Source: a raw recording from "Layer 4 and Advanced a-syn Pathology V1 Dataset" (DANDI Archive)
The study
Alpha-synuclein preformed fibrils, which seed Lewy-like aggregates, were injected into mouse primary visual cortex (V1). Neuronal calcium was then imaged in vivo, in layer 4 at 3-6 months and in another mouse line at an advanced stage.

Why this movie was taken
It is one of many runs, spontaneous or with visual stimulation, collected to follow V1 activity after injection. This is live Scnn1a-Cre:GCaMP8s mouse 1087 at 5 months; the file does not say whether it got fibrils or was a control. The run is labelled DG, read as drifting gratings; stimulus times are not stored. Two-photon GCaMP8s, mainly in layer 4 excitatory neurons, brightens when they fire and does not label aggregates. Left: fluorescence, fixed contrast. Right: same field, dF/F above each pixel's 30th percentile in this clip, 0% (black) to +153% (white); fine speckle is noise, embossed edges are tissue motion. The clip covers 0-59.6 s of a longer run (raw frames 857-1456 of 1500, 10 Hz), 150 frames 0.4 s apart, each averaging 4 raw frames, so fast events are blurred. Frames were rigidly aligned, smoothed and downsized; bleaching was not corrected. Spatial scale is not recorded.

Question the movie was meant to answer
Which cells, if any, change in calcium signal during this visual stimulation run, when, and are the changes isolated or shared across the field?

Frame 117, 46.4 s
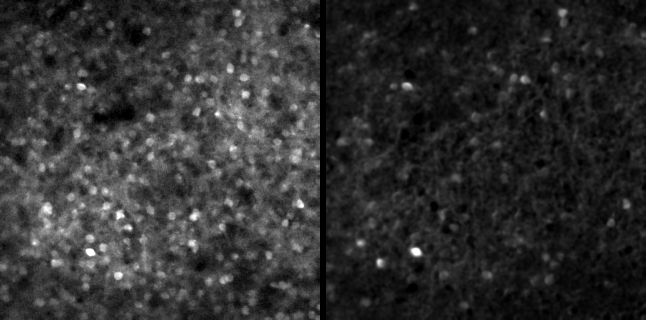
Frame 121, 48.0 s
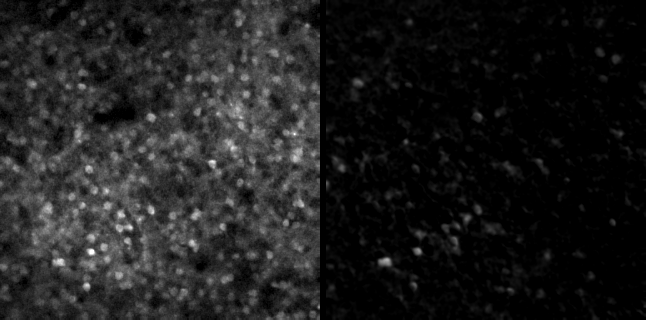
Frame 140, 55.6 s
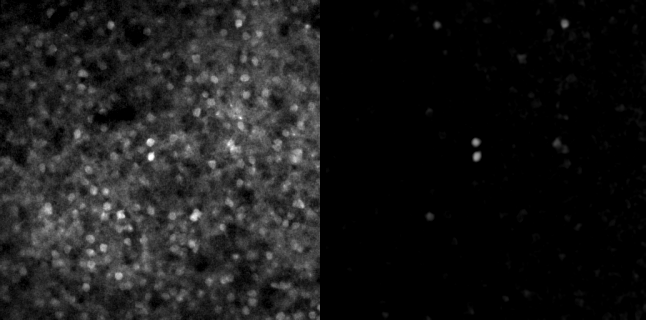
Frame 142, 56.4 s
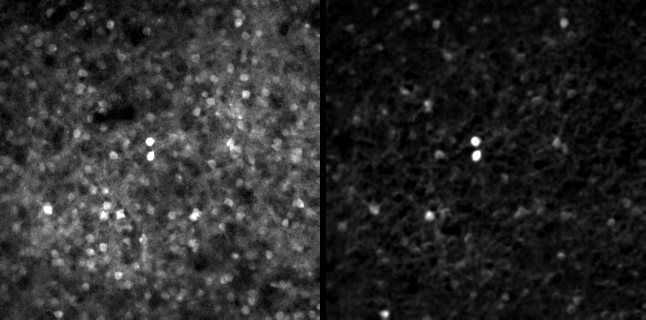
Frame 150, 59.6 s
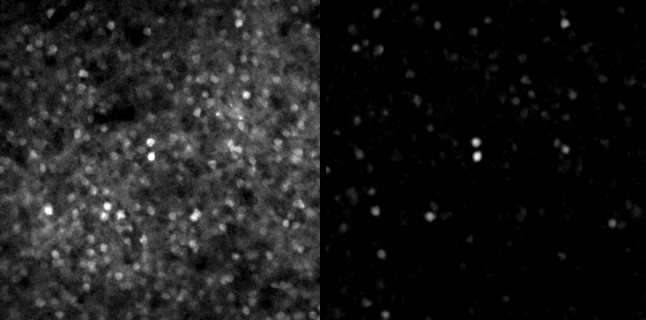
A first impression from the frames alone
Two neighbouring neurons switch on late and fire as a near-identical pair for several seconds. Both cells are silent until about 50 s. They then rise together in two waves, only partly fade, jump to display saturation in the same 0.4 s step at 56.4 s, and dim together at 59.6 s. The earlier trace comparison gave a correlation of about 0.9. Neighbours elsewhere usually part company: the stacked pair, the cells above the vessel, and the vessel-edge cell and its neighbour all differ in timing. Other members of the 54.4 s group do not share the pair's 56.4 s jump, so a field-wide input alone does not explain it. Possible causes are a shared thalamic afferent, strong recurrent coupling, matched tuning (known from other work to be commoner in clonally related sister cells), or one cell bleeding optically into the other.

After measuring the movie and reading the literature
Adjacent neurons switch on together, others join
Two neighbouring cells in a mouse's visual cortex, nearly quiet for about 50 seconds, lit up together for the last 8 seconds; they are truly separate cells, but a few distant cells followed a similar course, and one shared episode cannot show whether the two are specially linked.

First, what could not be tested. Stimulus times are not stored, the clip holds one epoch and ends before it is over, and neither of the mouse's two other movies shows this field. The cause of the pairing is therefore untested.

What is seen is one pair in one epoch of one movie. Two adjacent somata rise from about 52 s, peak near 52.8 and 54.4 s and plateau from 56.4 s. Their correlation, 0.95, is the highest of about 44,000 pairs. They are two cells: the midpoint rises about a tenth as much as the somata, and other equidistant points hardly change. Surrounding tissue keeps its pattern (r = 0.98), so focus shift does not explain it.

'Near-identical' goes too far. Most core pixels sit at the display ceiling on the plateau, frames average 0.4 s, and unclipped rims correlate at 0.82 within the epoch. The lower cell leads at onset by about one frame. Earlier, the lower cell has its own small event at 24.8 s and the upper at 44.8 s. A bare step correlates 0.95 and 0.93 with the two traces, so one switch-on dominates.

The claim that other cells lack the 56.4 s jump is wrong. A cell 85 px away has the largest jump of 355 ROIs and follows the upper cell at 0.92, against 0.88 for the neighbour. Re-chosen distant cells explain 89% of the upper cell's variance, against at most 72% for time-shifted copies. But this is not a field-wide event: 14 of 355 ROIs rise late, no more than chance (P = 0.39); only the five strongest exceed it (P = 0.03), and two of those are the pair.

Evidence for a local link also survives. After the best distant cells are removed, the pair still correlates at 0.59, reached by 1 of 60 near and 2 of 600 far active pairs. Moderately correlated neighbours are over-represented in this movie before the epoch (11 against 2.7 expected), though in only one of the other five movies. Because the pair was picked as the best and is clipped, this remains suggestive.

Weak clustering of similarly tuned neighbours is established in mouse V1 (PMC5078743; PMC4974656), and clonal layer 4 cells connect preferentially in barrel cortex (PMC5133762). Only another example is left as new.

My reading (inference): shared drive to similarly responsive cells, about 60%; locally specific coupling about 20%; coincidence about 10%. No source paper or treatment was found, so nothing can be said about synuclein.

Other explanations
1. Locally specific coupling (direct synapse, private shared afferent, sister cells): about 0.2. For: residual r 0.59, matched by 2 of 600 far pairs; top pair in the field. Against: one epoch; separate small events at 24.8 and 44.8 s; an equal match 85 px away. 0.4 s sampling cannot resolve synaptic lag.
2. Chance coincidence of independent slow events: about 0.1. For: one switch-on drives r; random placement puts two of 5 strong late cells this close in 4.9% of draws and two of 14 in 40%. Against: position-permutation P = 0.002, post hoc; time-shifted A never reaches the observed match with distant cells.
3. Bleed-through or one cell counted twice: about 0.02. Against: trough, control points, separate earlier events.
4. Focus shift or motion: about 0.02. Against: surroundings unchanged, r = 0.98.
5. Neuropil or field-wide brightness swing as sole cause: about 0.02. Local neuropil does not step up at 52 s, though 56.4 s falls on a field-wide upswing (global 280 to 320), which explains part of that step.
6. Fibril-driven hyperactivity: about 0.04, untestable; treatment not stated.

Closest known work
Nearest, opened: PMC5078743 (passages). Mouse V1 cells in the same minicolumn tend to share orientation tuning in layers 2/3 and 4, and noise correlation falls with horizontal distance (a similar but non-significant tendency in some layers). Same: V1 neighbours responding alike. Differs: anaesthetised, stimulus known, population statistics, vertical alignment. What is left as new: only one further example, in a layer 4 GCaMP8s field.
- PMC4974656 (passages): tuning similarity in mouse V1 falls with distance, weak but significant clustering. Differs: tuning measured with flashed gratings.
- PMC5133762 (passages): sister neurons in layer 4 of barrel cortex preferentially connect reciprocally; cites clonally related visual cortex neurons as similarly tuned. Differs: slice paired recordings; no lineage or connection data here.
- PMC8643497 (passages): striatal fibril seeding raised pairwise correlations in S1 during whisking, not at rest. Differs: region, injection site, controls present.
- PMC8376248 (abstract only, not opened): coactive ensembles in awake mouse V1 layer 2/3.

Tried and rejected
- Bleed-through: rejected. Focus shift: rejected.
- Wider late group as a population event: 14 of 355 ROIs, P = 0.39, so dropped.
- Registration of the two other movies of mouse 1087, with flips and +/-10 degree rotation: no match; positive control 0.98.
- Circular-shift null: near-pair maximum median 0.59, 95th percentile 0.78; one or more of 200 draws reached the observed value exactly, which happens when both cells receive the same shift. Pairs with r > 0.8: 26 in the field against a median of 1, only 1 of them at 11-16 px.
- Position permutation: P = 0.002, but post hoc. Near-pair enrichment at r > 0.8 alone is not significant (1 of 315, P = 0.09).
- Near-pair enrichment (r > 0.6) in other movies: present in 756, absent in 814, 810, 860 and 166.
- Lag: zero lag 0.72, A one frame after B 0.48; too coarse for direction.
- Processing: 4-frame averaging (0.4 s) blurs spikes and raises apparent synchrony; the clip ceiling flattens the plateau; the 30th-percentile baseline sets the zero level; the excerpt ends while both cells are still active, so offset and recurrence are unseen. None of these creates two separate somata brightening together, but they can produce the 'near-identical' look.

